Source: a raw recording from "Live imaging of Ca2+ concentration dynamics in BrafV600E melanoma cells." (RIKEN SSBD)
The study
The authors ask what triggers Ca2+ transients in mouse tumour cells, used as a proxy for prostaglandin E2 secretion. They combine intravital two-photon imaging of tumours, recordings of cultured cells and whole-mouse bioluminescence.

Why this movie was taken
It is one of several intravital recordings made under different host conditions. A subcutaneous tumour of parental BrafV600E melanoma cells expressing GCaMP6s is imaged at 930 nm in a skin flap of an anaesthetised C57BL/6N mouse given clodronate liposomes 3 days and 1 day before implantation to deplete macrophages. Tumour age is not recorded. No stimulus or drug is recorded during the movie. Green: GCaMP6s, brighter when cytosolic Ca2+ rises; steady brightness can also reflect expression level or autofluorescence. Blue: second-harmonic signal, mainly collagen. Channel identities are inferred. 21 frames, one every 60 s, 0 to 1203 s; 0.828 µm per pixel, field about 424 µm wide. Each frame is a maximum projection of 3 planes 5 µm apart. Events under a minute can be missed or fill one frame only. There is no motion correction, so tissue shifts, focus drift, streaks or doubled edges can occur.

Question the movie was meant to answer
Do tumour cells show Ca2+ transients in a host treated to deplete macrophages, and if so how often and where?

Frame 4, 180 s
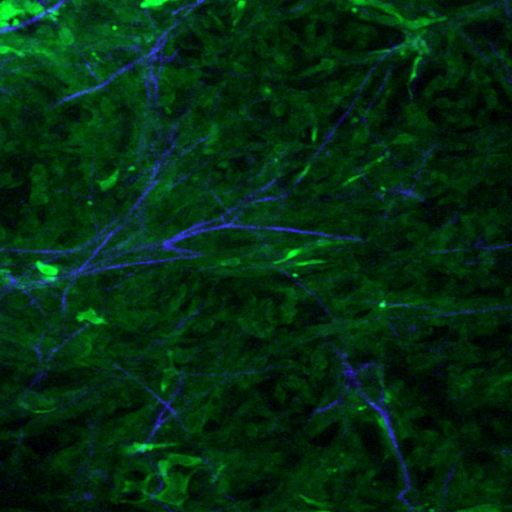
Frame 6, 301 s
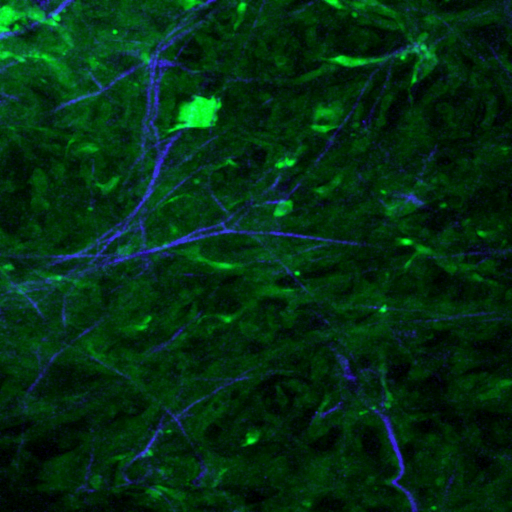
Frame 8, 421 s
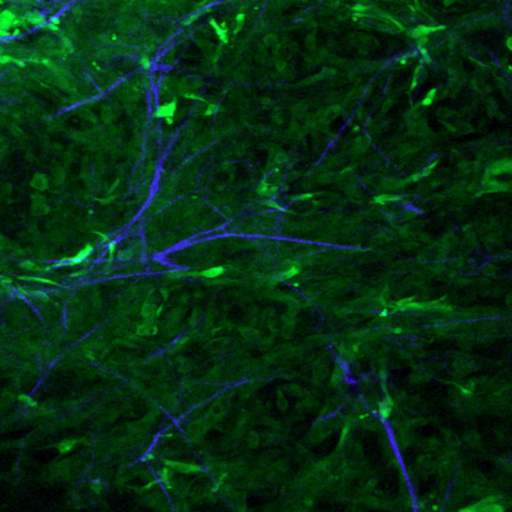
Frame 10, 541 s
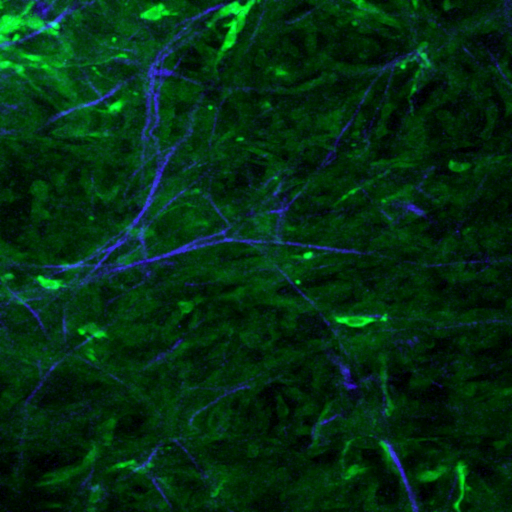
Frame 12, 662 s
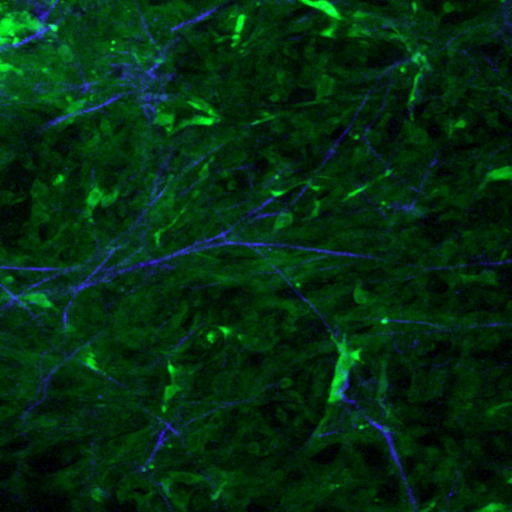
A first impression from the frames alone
Two neighbouring oscillators drift into phase, producing apparent synchrony at 1143 s. Allowing for the steady tissue drift, the upper cell appears to fire at about 120, 481, 782 and 1143 s. The lower cell peaks at 361, 722 and 1143 s, already rising at 1083 s. The lower cell leads the next upper firing by about 120 s, then 60 s, then 0 s. The notes describe the lower cell and the final pairing but not this progression. Shrinking lag is what two independent clocks of slightly different period would give, and it explains a joint firing without a relay. Weak coupling that pulls the cells together would look the same. The upper cell's identity is judged by eye from position and outline.

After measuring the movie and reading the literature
Two tumour cells fire together, probably by chance
Two tumour cells about 50 micrometres apart each flash with calcium roughly every six minutes, and the gap between their flashes shrinks over three rounds until they light up in the same frame, but distant cell pairs in the same movie also do this, so no communication between the two is needed to explain it.

The test that would settle this, long recording of the pair at second resolution or with coupling blocked, does not exist here. What follows concerns one pair and three paired cycles.

The first reader saw two elongated melanoma cells whose Ca2+ flashes draw closer until both are lit at 1143 s. That is in the pixels. Once the 41-pixel drift is removed, each set of flashes returns to one place. The upper cell's outline repeats well in four comparisons (0.88-0.98), less well in frames 16 and 20 (0.78, 0.68). In frame 20 it is doubled into a mirror image, as a scan gives when tissue moves back over the beam.

By peak frame the lower cell leads by 120, 60 and 0 s. By signal centroid the lags are 127, 101 and 36 s; by onset, 120, 60 and 60 s. The approach is real, the final synchrony only approximate: the lower cell is already lit a frame earlier. One-minute sampling rounds the lags into a neat sequence. The cells lie about 51 um apart with others between, so 'neighbouring' is loose.

Does it mean the cells influence each other? Probably not. In this tumour five to seven minutes is the commonest interval, and 23 cells with four or more flashes were far more regular than random placement. In a crowd of similar clocks some pairs must converge. By centroid timing 4 of 100 near, 13 of 306 intermediate and 42 of 1165 far pairs did so; simulated independent clocks gave 2.5-3.0%. Trace correlation is about zero at every distance.

Some evidence points the other way. By peak timing at low thresholds, near pairs converged more often than far ones: 6 of 147 against 26 of 1646, and 5 of 101 against 16 of 1097 (p 0.04 and 0.03). These are 2 of 18 settings, uncorrected, and include the pair that prompted the test. The coincidence test was too blunt to see 15 coupled pairs. I therefore leave coupling at one in ten.

Nor is a steady drift shown. Clocks with identical periods and ordinary jitter, starting two frames apart, give the lags 2, 1, 0 in 4-5% of runs. A relay through a process between the cells fits two cycles and fails in the third.

The source paper was not found. Random Ca2+ intervals within cells are established elsewhere (PMC2917103); this is an ordinary example.

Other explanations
1. Weak coupling pulling the cells into phase (about 10%). For: lag falls by peak and centroid; slight near-pair excess by peak timing at low thresholds, 2 of 18 settings. Against: no excess by centroid or onset in any setting; onset lags stop at 60 s; trace correlation about 0. Not excluded.

2. Relay through material lying between (about 5%). For: a process at x~426, y~175 fires at 60, 421 and 902 s, so the first two cycles read lower 0/361, middle 60/421, upper 120/481 s. Against: in the third cycle the upper cell fires (782 s) before the middle (902 s), and the middle is silent at 1083-1143 s. 51 um in 120 s is about 0.4 um/s, slower than usual intercellular Ca2+ waves (established knowledge).

3. Wrong upper cell or motion artefact (about 5%). For: frame 20 is folded and matches at only 0.68; frame 16 at 0.78. Against: the other four comparisons are 0.88-0.98, and the second lobe is mirror-symmetric.

4. Common brightness or focus change (very unlikely here). Mean green is 41.9-46.7 throughout and pairwise r about 0. In clodronate N2 a global component exists (r 0.26-0.37 at all distances), so synchrony there is untrustworthy.

PROJECTION AND SAMPLING: each frame is a maximum over three planes, so a cell above or below could be merged with the upper one; the repeated outline argues against this except in frame 20. Sampling at 60 s rounds every lag to a whole minute and can itself produce the neat 120-60-0 sequence; events shorter than a minute may have been missed.

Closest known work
PMC2917103 (opened, keyword passages) is nearest: cellular Ca2+ spikes form random interval sequences, some cells rare and irregular, others faster and more periodic. Same: independent noisy Ca2+ clocks, which suffice here. Differs: modelling and cultured astrocytes, no tumour, no lag between neighbours.

PMC10945702 (opened, keyword passages): Ca2+ transients trigger PGE2 discharge in MDCK cells. Same: spontaneous single-cell transients seen with a genetically encoded reporter. Differs: epithelial culture; the passages seen give frequencies and count simultaneous firing of adjacent cells as one transient, with no pairwise lag.

PMC11496778 (not opened; abstract opening): PGE2 from single cells after induced Ca2+ transients; not about timing between producers.

Searches for coupled tumour or cell networks returned beta-cell, neuronal and glioma papers, none opened. Left as new: only that this pattern of chance convergence is seen in one melanoma pair in vivo.

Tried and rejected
Near-pair coincidence at 0-2 frames: no excess, but the positive control (15 copied pairs) was not detected, so weak. Distance test for convergence repeated over 3 thresholds, 3 timing rules and 2 merging rules with this pair's hand-measured traces added: 2 of 18 settings p<0.05, both by peak. The first survey had missed the dim upper event at 782 s and so did not count this pair. Repeated relay: present in cycles 1-2, broken in 3. Whole-frame mirror-fold search is non-specific, since many rows reach r about 0.8; the frame-20 fold rests on its local peak and its appearance. 6-s movies: Figure4D N2, convergence to 36 s or less in 1 of 20 near and 9 of 56 far pairs; N1 only one testable pair. Regularity in other movies: clodronate N2 not more regular than random (5 cells, p 0.28), day 14 not clearly (5 cells, p 0.12), NOG yes (57 cells, CV 0.30 v 0.49), so six-minute regularity is not general. Automatic regions can split one moving cell; counts are approximate.

